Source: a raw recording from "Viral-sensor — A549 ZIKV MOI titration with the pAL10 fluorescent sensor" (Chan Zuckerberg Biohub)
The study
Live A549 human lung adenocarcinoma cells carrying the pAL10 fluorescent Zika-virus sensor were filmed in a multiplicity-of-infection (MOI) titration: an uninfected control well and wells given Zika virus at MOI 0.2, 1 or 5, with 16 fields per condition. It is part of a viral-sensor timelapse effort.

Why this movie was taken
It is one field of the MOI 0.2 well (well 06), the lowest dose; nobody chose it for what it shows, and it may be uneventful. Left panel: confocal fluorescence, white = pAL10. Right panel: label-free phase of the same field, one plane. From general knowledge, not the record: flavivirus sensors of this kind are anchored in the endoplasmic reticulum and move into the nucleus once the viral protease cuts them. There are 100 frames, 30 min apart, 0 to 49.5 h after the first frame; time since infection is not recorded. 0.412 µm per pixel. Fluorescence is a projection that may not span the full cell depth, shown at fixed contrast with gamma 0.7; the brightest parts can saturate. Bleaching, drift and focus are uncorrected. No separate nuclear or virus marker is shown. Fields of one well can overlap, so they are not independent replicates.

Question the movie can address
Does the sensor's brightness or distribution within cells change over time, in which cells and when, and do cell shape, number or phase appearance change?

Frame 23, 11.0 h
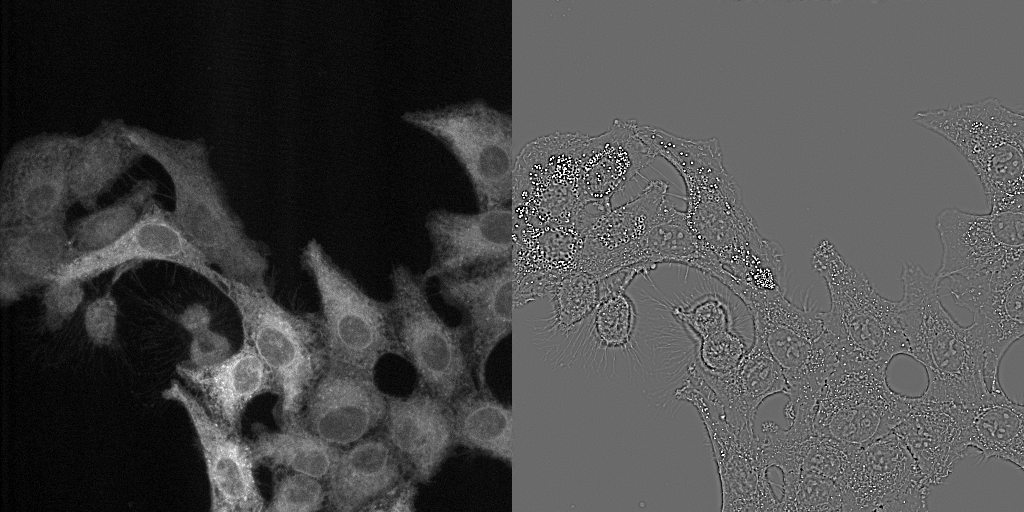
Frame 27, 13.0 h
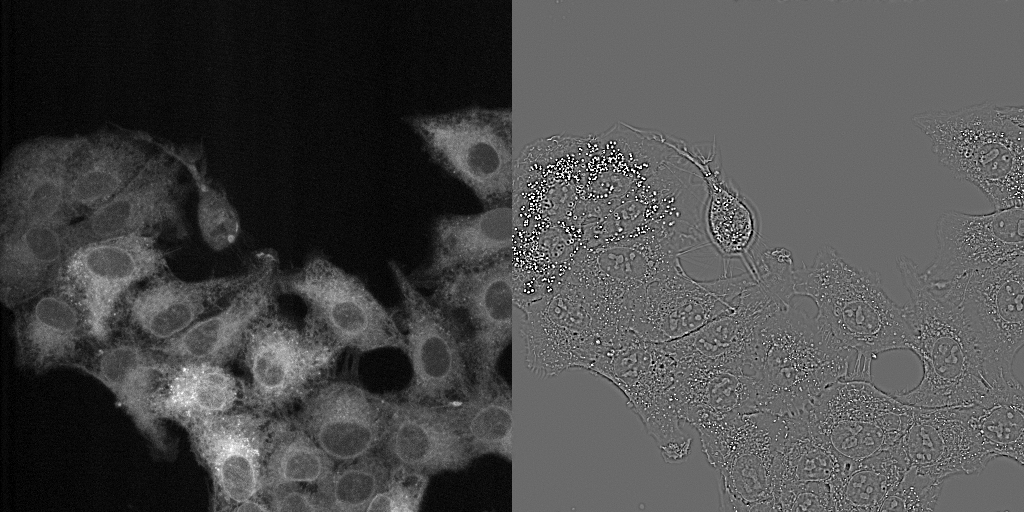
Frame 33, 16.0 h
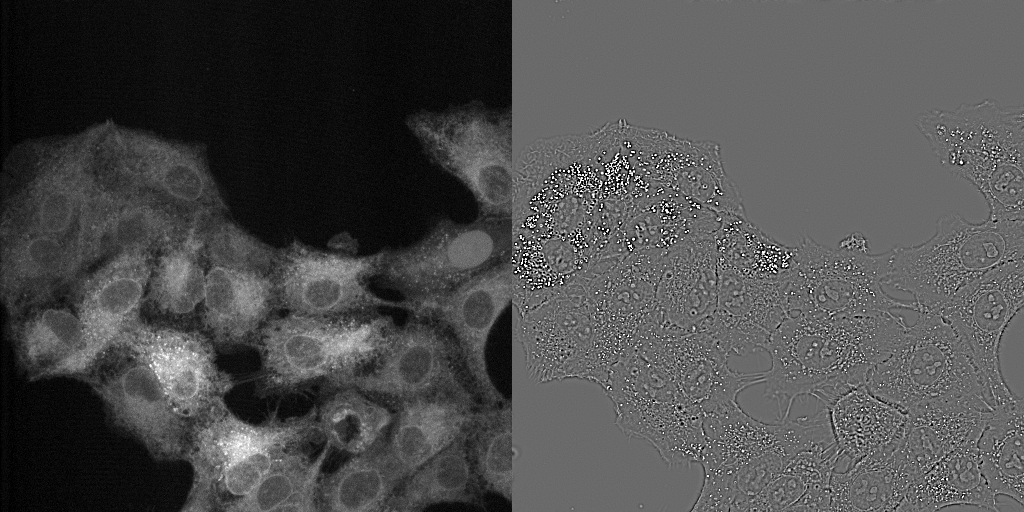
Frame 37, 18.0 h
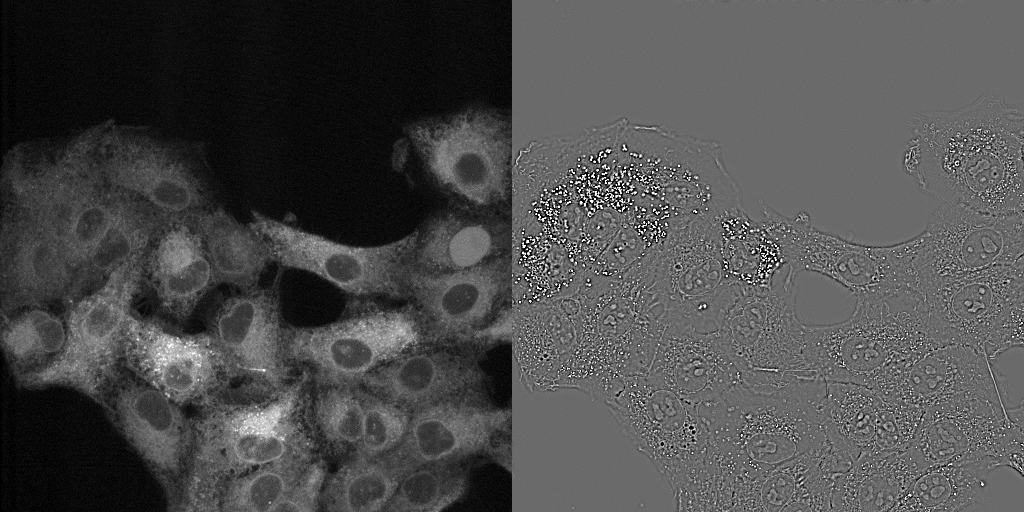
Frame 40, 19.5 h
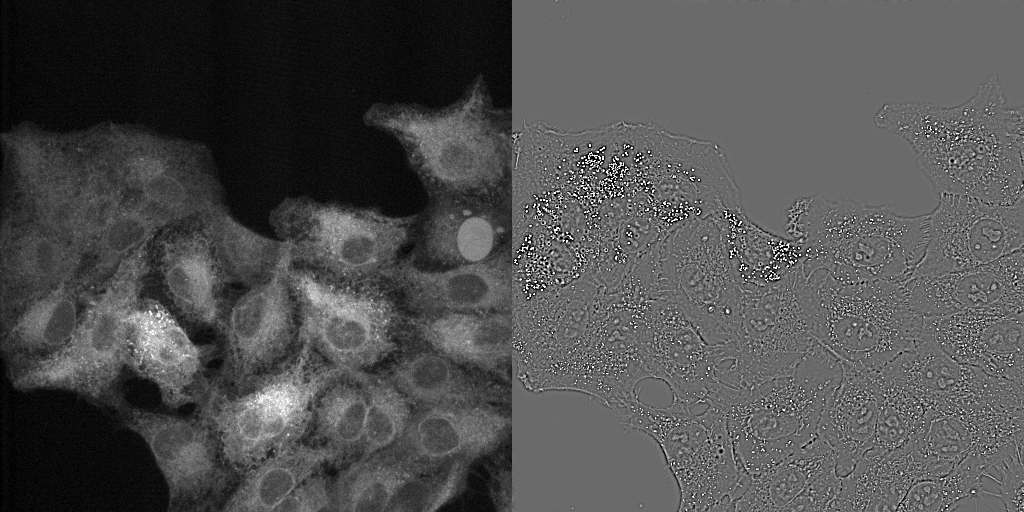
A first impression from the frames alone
One cell moves its sensor into the nucleus over many hours, empties its cytoplasm, then collapses. Frames: the nucleus matches its neighbours at 11.0 h, is evenly filled by 13.0 h and exceeds its cytoplasm from about 15.5 h. It stays bright above a very dim cytoplasm until 33.5 h, and the cell is a blebbed remnant by 34.0 h. Neighbours under the same focus conditions keep rimmed, sensor-poor nuclei. Established: cleavage of an ER-tethered flavivirus reporter lets the fluorescent part enter the nucleus. Inference: Zika protease activity followed by death, with a delay of about 20 h in a cell that looks healthy almost to the end. No virus marker is present, so infection is not proven.

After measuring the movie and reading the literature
Zika sensor fills one nucleus before cell death
In a well given a low dose of Zika virus, one cell slowly gains a bright nucleus and loses the sensor's cytoplasmic signal, then dies abruptly about 21 hours later, a sequence already published for Zika-infected cells of this type with a similar sensor.

Infection, protease cleavage and the cause of death are not tested in these data: there is no virus stain, inhibitor, non-cleavable sensor or caspase marker, and control deaths were not counted.

What is seen: one A549 cell in the low-dose Zika well starts with a nucleus darker than its cytoplasm (ratio 0.44-0.60 at 9.5-10.5 h), as in its neighbour. By 12.5 h the two are almost equal (0.94), while the neighbour stays near 0.4. The first part of that change is a dimmer cytoplasm reading; the nucleus itself gains from about 12.5 h. From 16 to 33.5 h the nucleus doubles in brightness, its surroundings lose nearly half their signal, and the ratio climbs from 2.4 to 8.8. In phase the cell stays flat with nucleoli, and at 34.0 h it is a blebbed remnant. Filling to collapse takes about 21 h; the panel edge leaves onset uncertain by an hour or two. Unchanged neighbours, stable background and an unsaturated nucleus rule out a display or focus cause. The projection could exaggerate the cytoplasmic loss if the cell thins, but not the sequence.

The pattern follows the infected wells. A fixed-threshold detector finds persistent bright nuclei in 3 of 3 infected movies and 0 of 3 uninfected ones. The controls gave 6 brief detections, two at nearly the same place two frames apart and two with high ratios, but no track of three (images). Each dose is one well. At MOI 1, three lineages repeat the order, so all four deaths followed came 20-24 h after filling. Three other converted cells were alive when last followed, at 12-15 h. The deaths were selected for traceability and give no population rate.

The best explanation, inferred, is Zika protease releasing the ER-anchored sensor, then virus-induced death. A leaky nucleus or caspase cleavage fits poorly, because filling precedes collapse by most of a day.

This is known. The record reports no findings, but McFadden and colleagues (PMC5850402) used a Zika-cleavable nuclear reporter in A549 cells, saw no nuclear signal in mock cultures, and timed death after it: over half within 16 h, about 80% by 40 h. The four deaths here are later than that half-way point but inside the span. Two dengue reporter papers show the same slow nuclear rise.

One incidental event, in one lineage: at MOI 1 a converted cell divided, with the sensor dispersed for about 4 h, and both daughters re-imported the sensor and died within about 3 h. How often this happens was not counted.

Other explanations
1) Host protease (caspase) cleavage or a leaking nuclear envelope in a dying cell. Against: filling starts about 20 h before collapse, the cell stays flat with nucleoli, and the nucleus ends far brighter than its surroundings instead of equalising. Not tested with a caspase marker. Probability 0.04.
2) Virus-independent conversion or a well effect. Against: 0 of 3 control movies have a track, and there are many at MOI 1. For: all controls are one well. Probability 0.03.
3) Focus, projection, bleaching or display artefact. Against: neighbours in the same frames, unsaturated nucleus, and the independent phase panel. Probability under 0.01 for the whole sequence. The projection may still exaggerate the cytoplasmic dimming if the cell thins or part of its depth is missed.
4) Rounded or mitotic cells read as bright nuclei. Does not fit the target (flat for about 18 h), but may explain the 6 control detections. Two of those had ratios of 5.1 and 6.1, and two were at nearly the same place in frames 11 and 13 of one movie, so they were not all single isolated hits. None formed a track of 3.
5) Death unrelated to infection. Control deaths were not counted here, so this rests on 3 similar MOI 1 lineages and on published counts. Probability 0.15.

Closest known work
PMC5850402 (McFadden 2018, opened) is nearest. Same: A549 cells stably carrying a Zika NS2B-NS3-cleavable GFP-NLS sensor, filmed live; nuclear GFP from 8-9.5 h, not in mock; death scored by DIC morphology and time from nuclear GFP to death measured; more than 50% dead within 16 h, about 80% by 40 h, under 10% of non-converted cells dead. Its text points to Fig. 4, Fig. 5 and Movies S1-S3. Differs: MOI 10, another construct, DIC instead of reconstructed phase. All 4 deaths followed here came later (20-24 h) than its 16 h half-way point, but within its 40 h span. In the passages read, mitosis is named only as a possible future use. Left as new: nothing in the finding itself.
PMC9640912 (opened by passages): ER-anchored NLS reporter, dengue, U2OS; translocation from about 8 h, linear rise, none in mock, protease-dead control.
PMC12336820 (opened by passages): same reporter family, dengue, nuclear signal from about 12 h and steadily rising.
PMC13288479 (not opened, abstract opening): Zika replication vesicles cluster on one side of the nucleus in A549; possibly relevant to indented nuclei at MOI 1.

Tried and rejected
Automatic back-tracking before about frame 43 often merged nucleus and cytoplasm (areas 1,600-1,950 px) and gave ratios of 2.0-2.6 at 12.5-15 h that contradict the discs; these were discarded as segmentation errors, and discs were used for onset. One neighbour disc at frame 20 missed the cytoplasm. Percentiles around the remnant were dominated by a bright neighbour and are uninformative. Automatic linking at MOI 1 breaks and may join different cells, so its tracks are not cell counts and no population delay or survival was computed. The MOI 1 delays are visual readings. Not run: death counts in controls, and the three unopened MOI 0.2 fields. Not possible: MOI 5 (not listed), virus or caspase staining, non-cleavable sensor. Focus, saturation, duplicate frames and bleaching were rejected as causes.

